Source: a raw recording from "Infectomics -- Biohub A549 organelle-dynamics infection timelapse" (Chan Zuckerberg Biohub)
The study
Live human A549 lung adenocarcinoma cells carrying fluorescent reporters are imaged in 3D over time on Mantis, a combined label-free and light-sheet fluorescence microscope, in three wells: uninfected (B2), dengue virus at MOI 5 (B3) and Zika virus at MOI 5 (B4), 81 fields each.

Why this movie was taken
It is one of many fields from the uninfected control well, which received no virus or vehicle, for comparison with the infected wells. It was not chosen for what it shows and may be uneventful. Left panel: fluorescence, green = CAAX-mScarlet (plasma membrane), magenta = H2B-IFP (nucleus). Right panel: label-free phase of the same field, one plane. There are 11 frames, 120 min apart, from 5 h to 25 h after the other wells were infected (taking the archive's 'hours post perturbation' as the first frame); 0.260 µm per pixel. Fluorescence is a projection that may not span the full cell depth, shown with gamma 0.7 and fixed contrast; the brightest parts can saturate. Bleaching, drift and focus are uncorrected. Fields of one well can overlap, so they are not independent replicates.

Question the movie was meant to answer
How do the membrane, nuclei and label-free appearance of uninfected A549 cells behave over these 20 h, as a baseline for the infected wells?

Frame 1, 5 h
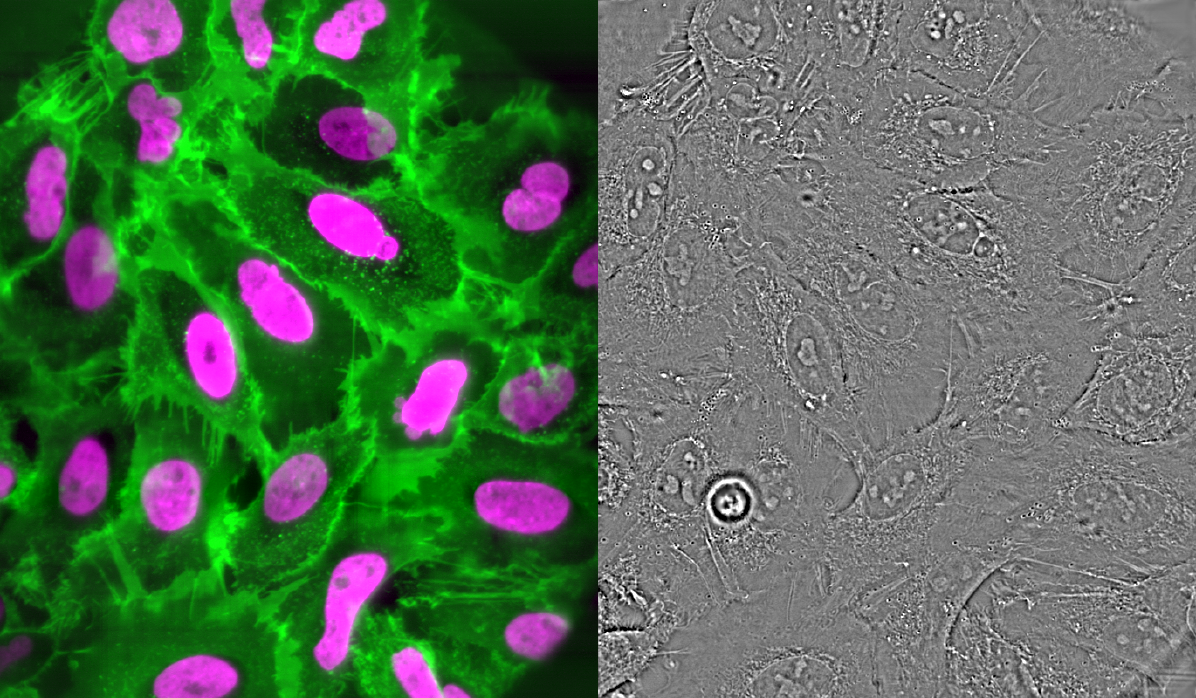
These A549 cells, a lung adenocarcinoma line with alveolar type II features, form a flat, nearly confluent sheet. CAAX-mScarlet is lipid-anchored to the inner face of the plasma membrane and also reaches endosomes; H2B-IFP is built into nucleosomes and reports chromatin. Phase contrast comes from differences in refractive index, so it shows nucleoli and the granular cytoplasm around nuclei, probably mitochondria, lipid droplets and other vesicles. Dengue and Zika replicate on remodelled ER membranes and can round up or kill cells; this virus-free well shows what growth, migration and imaging do by themselves.

At 5 h the cells are well spread and in interphase: no nucleus shows condensed mitotic chromosomes, and nucleoli are distinct. Neighbours meet at ragged, membrane-rich borders with spiky protrusions or retraction fibres, and some lamellae seem to overlap, with membrane signal covering part of a nucleus. One central cell holds many CAAX puncta, probably endocytic vesicles. Several nuclei are lobed or carry small chromatin buds, so abnormal nuclear shape exists without virus, plausibly from this aneuploid line's faulty divisions or weak lamina. H2B brightness varies widely, mostly reflecting reporter expression, with DNA content perhaps contributing. One round, refractile body without obvious H2B is probably debris or a dead-cell remnant.

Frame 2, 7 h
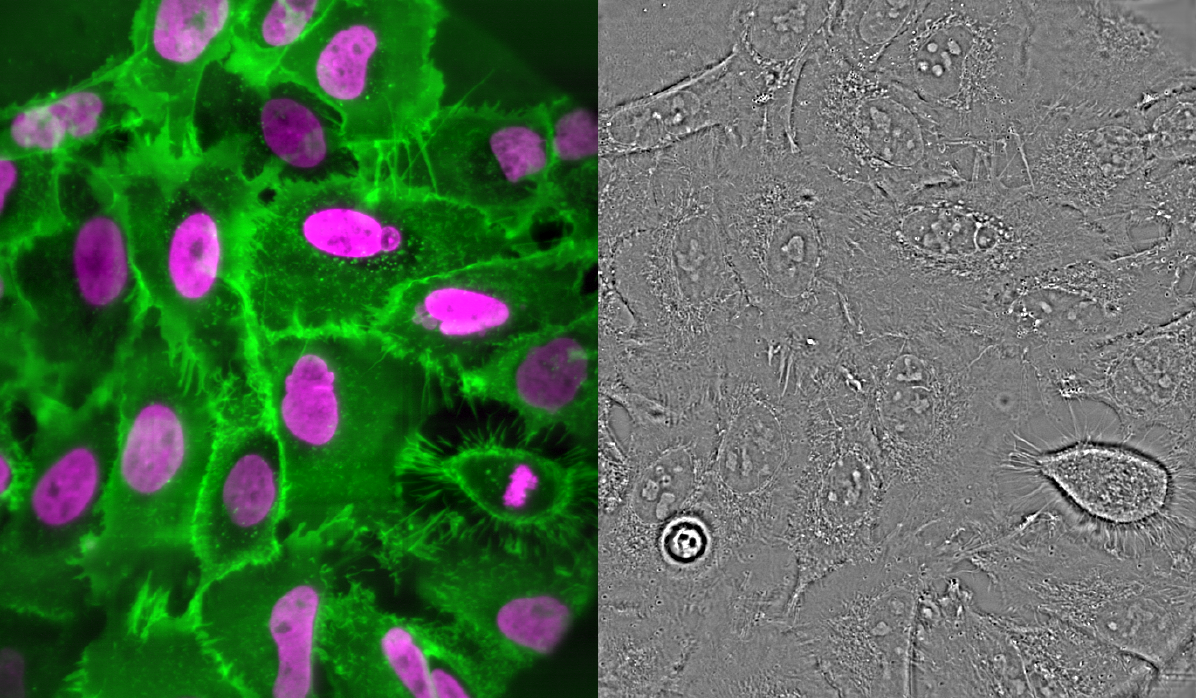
One cell has entered mitosis. Its H2B chromatin is compacted into a ragged-edged plate, consistent with late prometaphase or metaphase, and nucleoli are no longer distinct in phase. It is probably the cell whose oval interphase nucleus lay nearly in the same place at 5 h, so condensation, alignment and retraction all fit within two hours. The cell body has drawn in to a thick teardrop, while CAAX-lined retraction fibres still span its former footprint. In other cells, rounding comes from adhesion loss, RhoA-driven cortical tension and osmotic pressure (PMC7423972). Without H2B, such rounding could be mistaken for viral damage.

A two-lobed H2B body seen at 5 h has probably come apart into two nuclei with a CAAX-rich border between them, and a short H2B spur points from one toward the other. They may be daughters of an earlier division still tied by a chromatin bridge. Other neighbours stay in interphase and migrate, some by a nuclear length or more. The budded and blebbed nuclei keep their protrusions; the bud's H2B now looks rim-like, suggesting sparse chromatin inside. Median nuclear H2B has dropped by nearly 30%, but unevenly, so imaging or reporter changes are likelier than chromatin loss.

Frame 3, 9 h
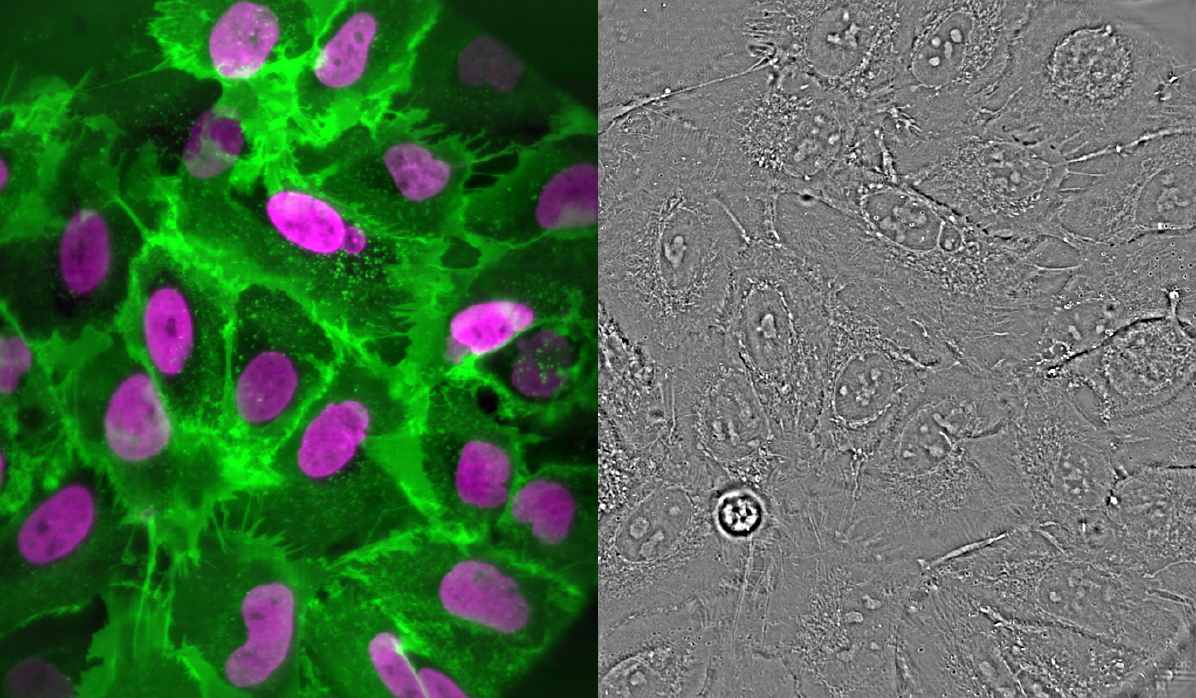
The mitotic cell has most likely divided and its daughters have respread. Where the H2B plate and retraction fibres were at 7 h, two similarly bright, slightly lobed interphase nuclei now lie side by side, and both cells look flat in phase. Anaphase and cytokinesis fell between frames, so kinship is inferred. Mitotic rounding here was transient and not damage.

An earlier segregation error is also showing itself. From one of the two nuclei that separated by 7 h, a fine H2B thread now runs at least 39 µm to the edge of the field, along a CAAX-lined strand also visible in phase. This is probably a chromatin bridge to its sister, drawn out as the cells crawl apart. In other cells, bridges commonly persist for hours into interphase and lengthen with migration (PMC7347108).

Several neighbours shift by about a nuclear length, and overlapping lamellae lay CAAX membrane across part of one nucleus. In the cell with the budded nucleus, CAAX puncta cluster near the bud, probably endosomes carried inward along microtubules. Its bud keeps its H2B-rich rim and central spot, and the blebbed and furrowed nuclei also keep their deformities while moving.

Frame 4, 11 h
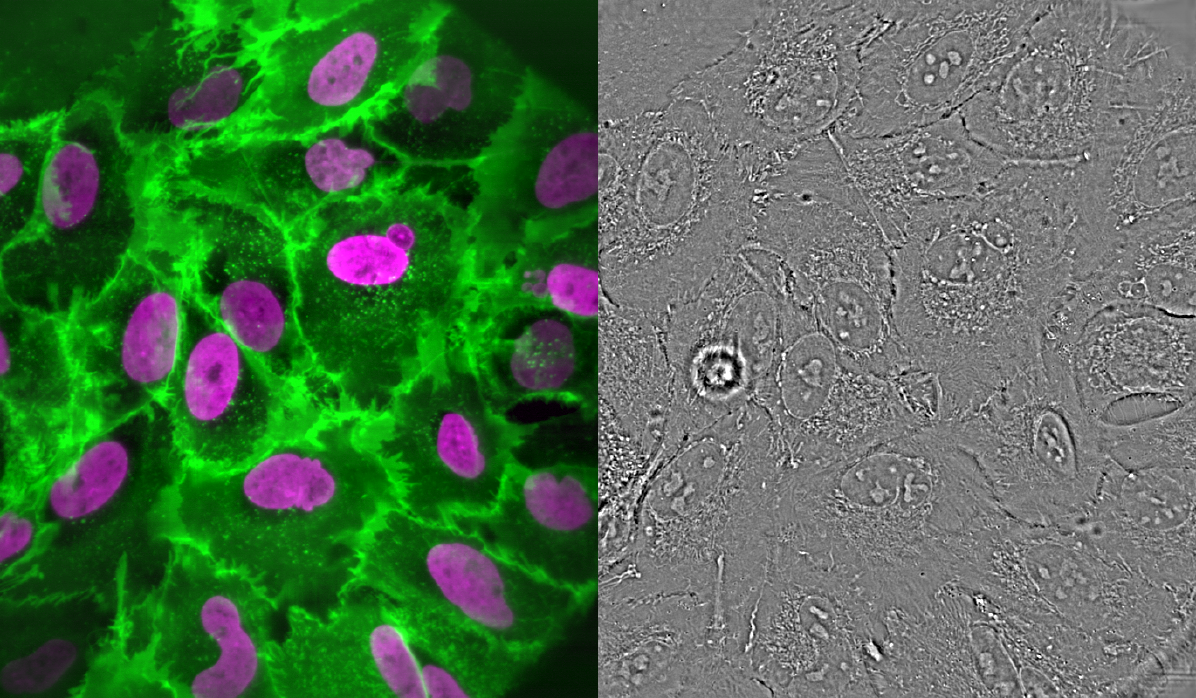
The sheet stays in interphase, with no condensed mitotic chromosomes or rounded cells, and the cells keep crawling and exchanging neighbours. Three nuclei that were spaced apart have drawn close together, with a CAAX-rich border still between at least two of them. The two presumed daughters have moved further apart and one nucleus has become narrower, as expected if they migrate independently. The chromatin bridge persists: its nucleus has crawled on, and the H2B thread still trails for about 37 µm before fading, so the bridge has outlasted at least one more two-hour interval under tension.

The budded nucleus has turned and its bud now lies on its upper side, while most CAAX puncta remain below. The bud and vesicles therefore need not be linked, despite their earlier proximity. In other cells, dynein, microtubules and actin flow rotate nuclei; that probably applies here. The bud stays intact, but the kidney-shaped nucleus has deepened its waist into a near dumbbell, perhaps squeezed by cytoskeletal tension acting on a compliant lamina.

A lens-shaped CAAX-free area has enlarged beside a dim nucleus and is sharply outlined in phase, probably a gap opened by diverging neighbours. Such gaps need no virus.

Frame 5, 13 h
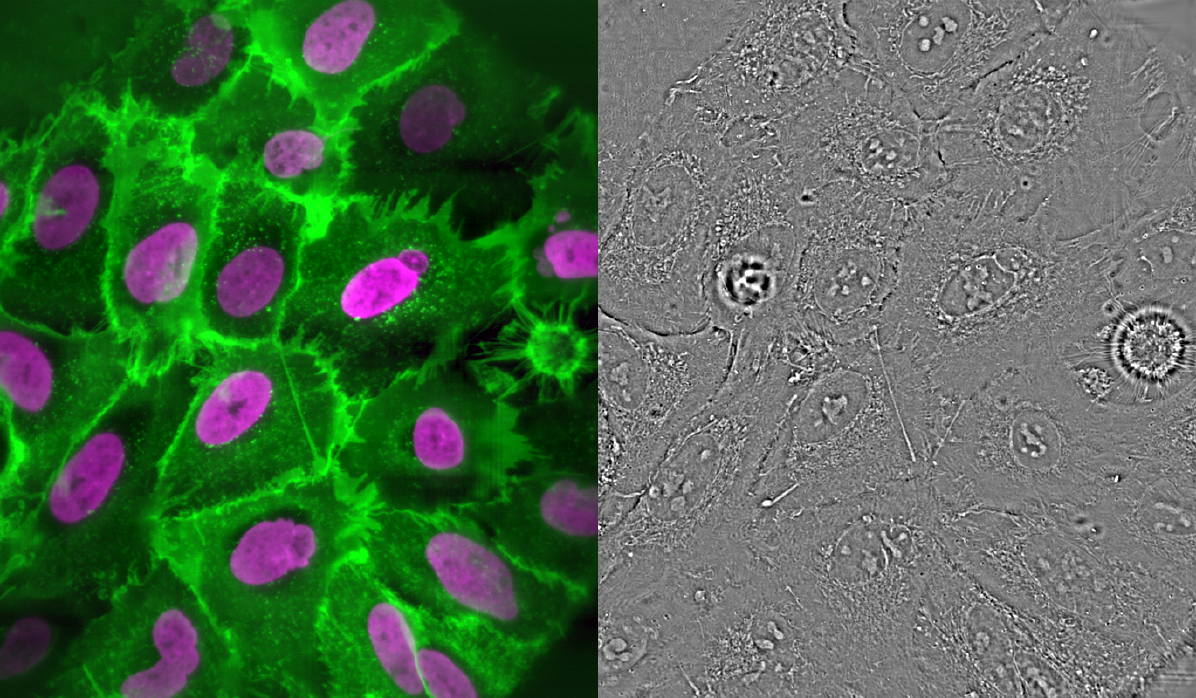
The cell with the dim nucleus beside the lens-shaped gap has probably rounded up. Where it lay flat at 11 h there is now a compact, strongly refractile sphere, with CAAX-lined retraction fibres still marking its former footprint. Mitotic entry would explain this, as in the earlier cell, but no H2B-positive chromosomes are visible. Its weak H2B may sit above the imaged depth, or the cell may be dying or detaching; later respreading into daughters would favour mitosis. The 11 h gap is no longer distinct and may have been early retraction.

Elsewhere, the three clustered nuclei have separated, so that crowding was transient. Only about 10 µm of the chromatin thread can now be followed from its nucleus; it may have broken, or its thin far part may have left the imaged depth. The budded cell keeps its bud and perinuclear CAAX puncta, and a spiky margin faces a CAAX-poor area, suggesting active protrusion or retraction. A presumed daughter's narrow nucleus has become rounder, so its elongation was reversible. The refractile body has moved along with one nucleus, suggesting debris carried on, or perhaps inside, that cell.

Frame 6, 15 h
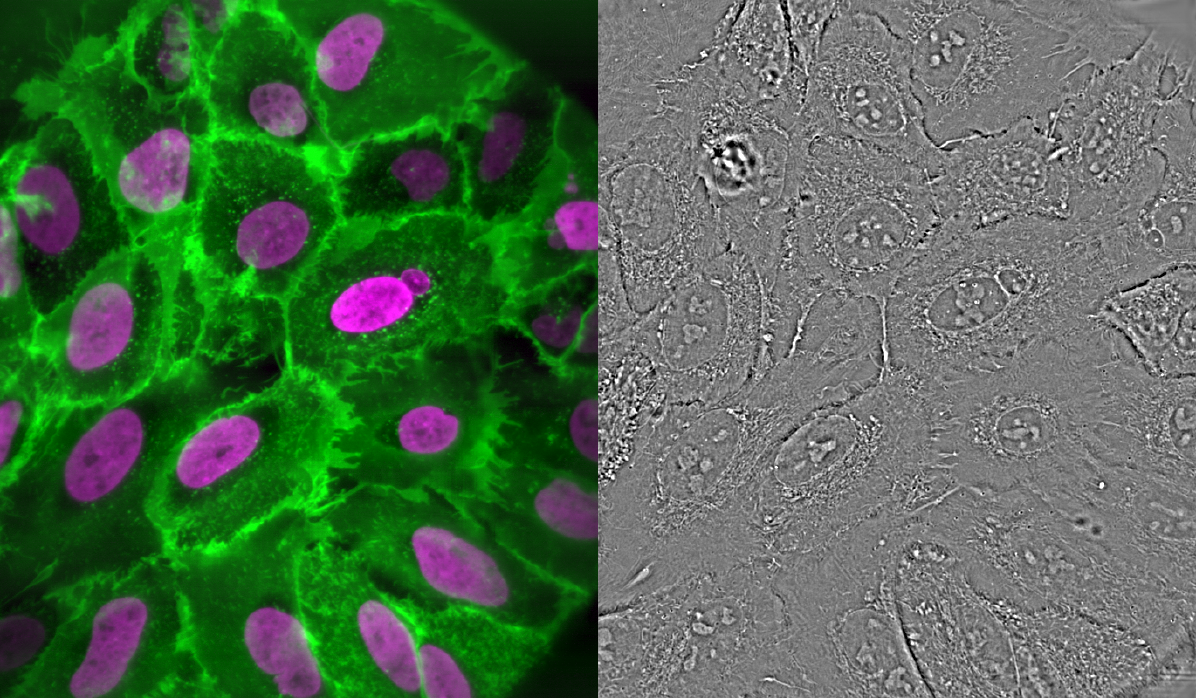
Dim-H2B cells have probably divided since 13 h. The refractile sphere and its radiating retraction fibres are gone, and two dim H2B nuclei now lie close together within a flatter, granular, angular area, favouring mitosis over death. In the upper part of the sheet, one dim nucleus of about 230 µm² is replaced by two equally dim, irregular ones of about 150 µm² each, with a CAAX-rich border between them; they look like daughters, and their summed H2B is close to the parent's. Neither division was caught, so a neighbour moving in remains possible.

The chromatin thread is long again: about 50 µm can be followed, with a sharp kink. It had therefore not been lost at 13 h, and the kink suggests a local attachment pulling on it; bridges in other cells bend acutely before breaking (PMC7347108).

Two central cells have crawled apart, leaving a thin CAAX-rich strand and curled membrane traces, probably a trailing tether and retraction fibres. The refractile body has kept pace as its cell advanced about a nuclear length, strengthening the case that it is attached or engulfed. The budded nucleus keeps its bud. The dumbbell nucleus has relaxed into a gently curved one, so its deep waist was at least partly reversible.

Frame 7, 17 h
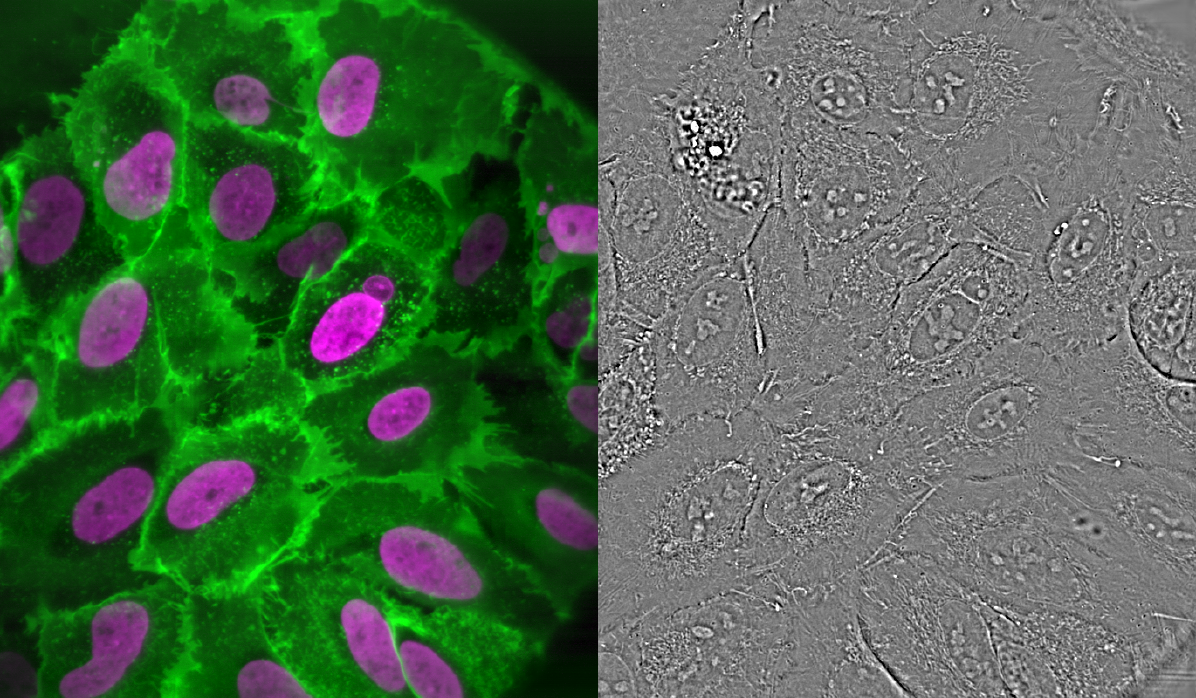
The refractile body has given way to a cluster of bright granules and vesicle-like bodies spread over much of its cell, and a few specks beside the nucleus are bright in the H2B channel. If the cell had engulfed a dead-cell remnant, this could be breakup in phagolysosomes, with residual chromatin or autofluorescence giving the specks. A remnant fragmenting on the surface, or the cell's own vacuolation, would look similar in a single plane. The nucleus is still intact, so the granules alone do not show death, and none of this needs virus.

A dim-nucleus cell, probably one of the upper pair of presumed daughters, has moved into the space between the two central cells. Its nucleus has travelled about 35 µm and become elongated and waisted under a neighbour's membrane edge, suggesting confinement. The chromatin thread is now visible for only about 17 µm, up to a neighbour's nucleus that may hide its end, so it has either shortened after a break or runs on out of sight.

The budded cell has narrowed and its CAAX puncta are denser around the bud; the bud remains intact. The lower-left nucleus is bent again, though less than at 11 h, so its bending fluctuates. The rounded cell's presumed daughters share a curved, sharply outlined border, so they remain thick.

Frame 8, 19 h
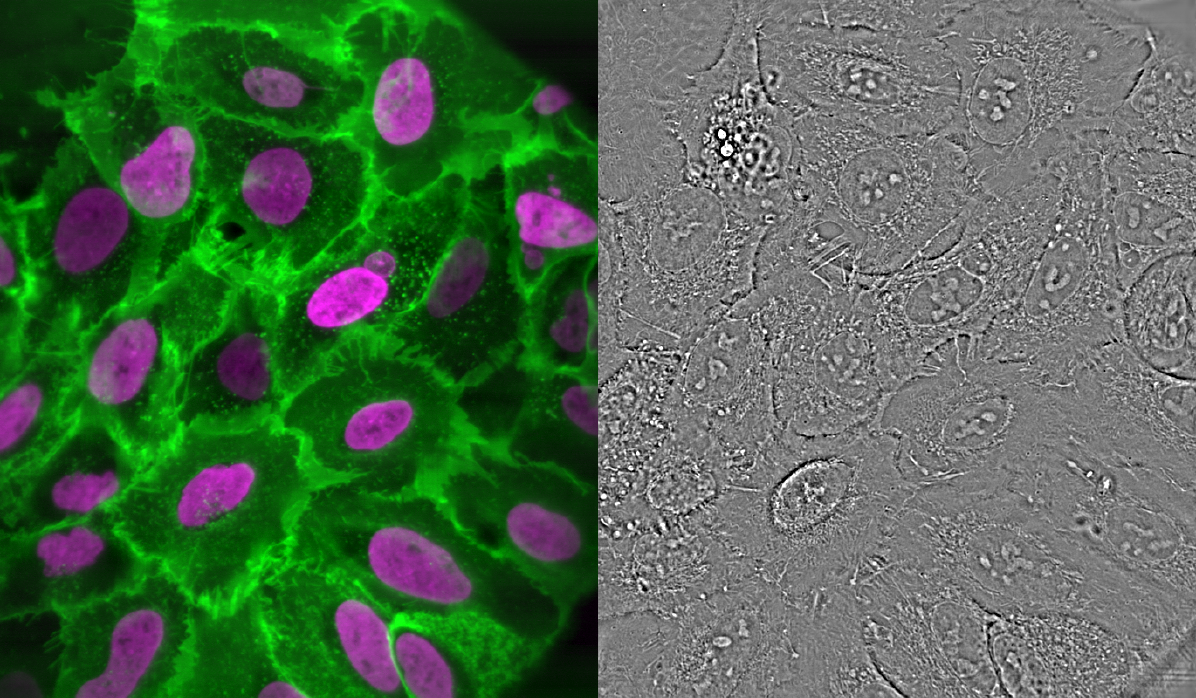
A cell in the lower left has probably divided since 17 h. Its single large oval nucleus, about 320 µm², is replaced by two smaller, irregular nuclei of about 170 and 190 µm² lying close together in granular cytoplasm, and their summed H2B matches the parent's to within about 6%. They look like newly re-formed G1 nuclei that have not fully expanded, but mitosis itself fell between frames. The adjacent nucleus stays in place and now has a stark refractile outline, so that cell may be thickening; its H2B is not clearly condensed, so mitotic entry is only a possibility.

The dim-nucleus cell has probably crawled on: the waisted nucleus has left the neighbour's membrane edge, and a rounder, equally dim one lies about two nuclear lengths below. Its waist was therefore reversible, supporting confinement. Near the vacated site, straight fibres, curled CAAX membrane and a small gap suggest slow adhesion release. The chromatin thread now ends freely after about 13 µm, without a visible partner, which fits a broken bridge.

The granule-filled cell keeps an intact, though indented, nucleus, so overt death is still not evident. The budded nucleus keeps its bud, while CAAX puncta spread beyond it on the bud side.

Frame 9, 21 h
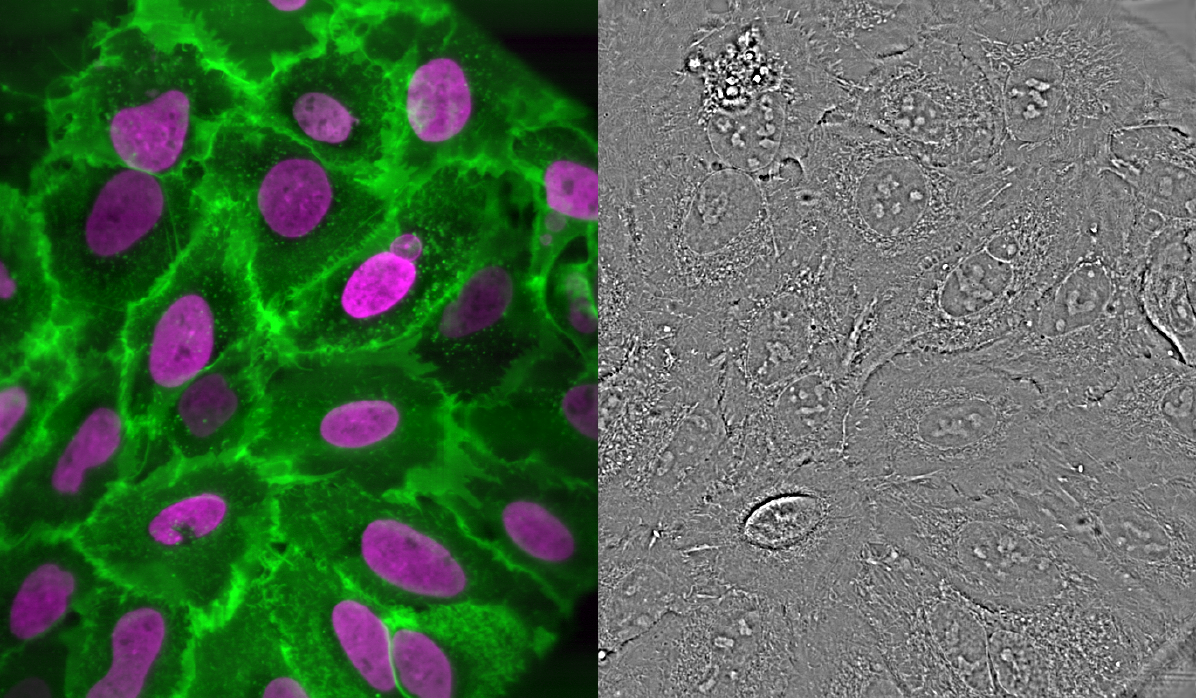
The sheet has sealed the small gap left by slow adhesion release: neighbouring cells now meet there along a CAAX-rich seam, and the straight fibres are gone in phase. Neighbours' lamellae have also withdrawn from over several nuclei, so overlaps are transient. The chromatin thread has drawn back to a curled nub of about 2 µm on its nucleus, as expected if the bridge broke and its slack stub recoiled, although a thin remainder out of depth cannot be excluded.

In the lower left, the two presumed daughters have probably crawled apart. Their nuclei are smoother and about 1.5 times larger in area, one long and waisted, which fits G1 nuclear expansion and supports division. The nearby refractile nucleus keeps its stark outline and has H2B-poor hollows, and its projected area is about 30% smaller than at 17 h, but its cell remains spread. Two hours without rounding weakens the case for mitotic entry; local thickening or indentation by vesicles is possible.

The granule-filled cell now holds its granules in a compact cluster to one side of an intact nucleus with clear nucleoli, so it is probably alive, though whether it engulfed debris remains unresolved. The budded nucleus keeps its bud, while CAAX puncta around it look sparser.

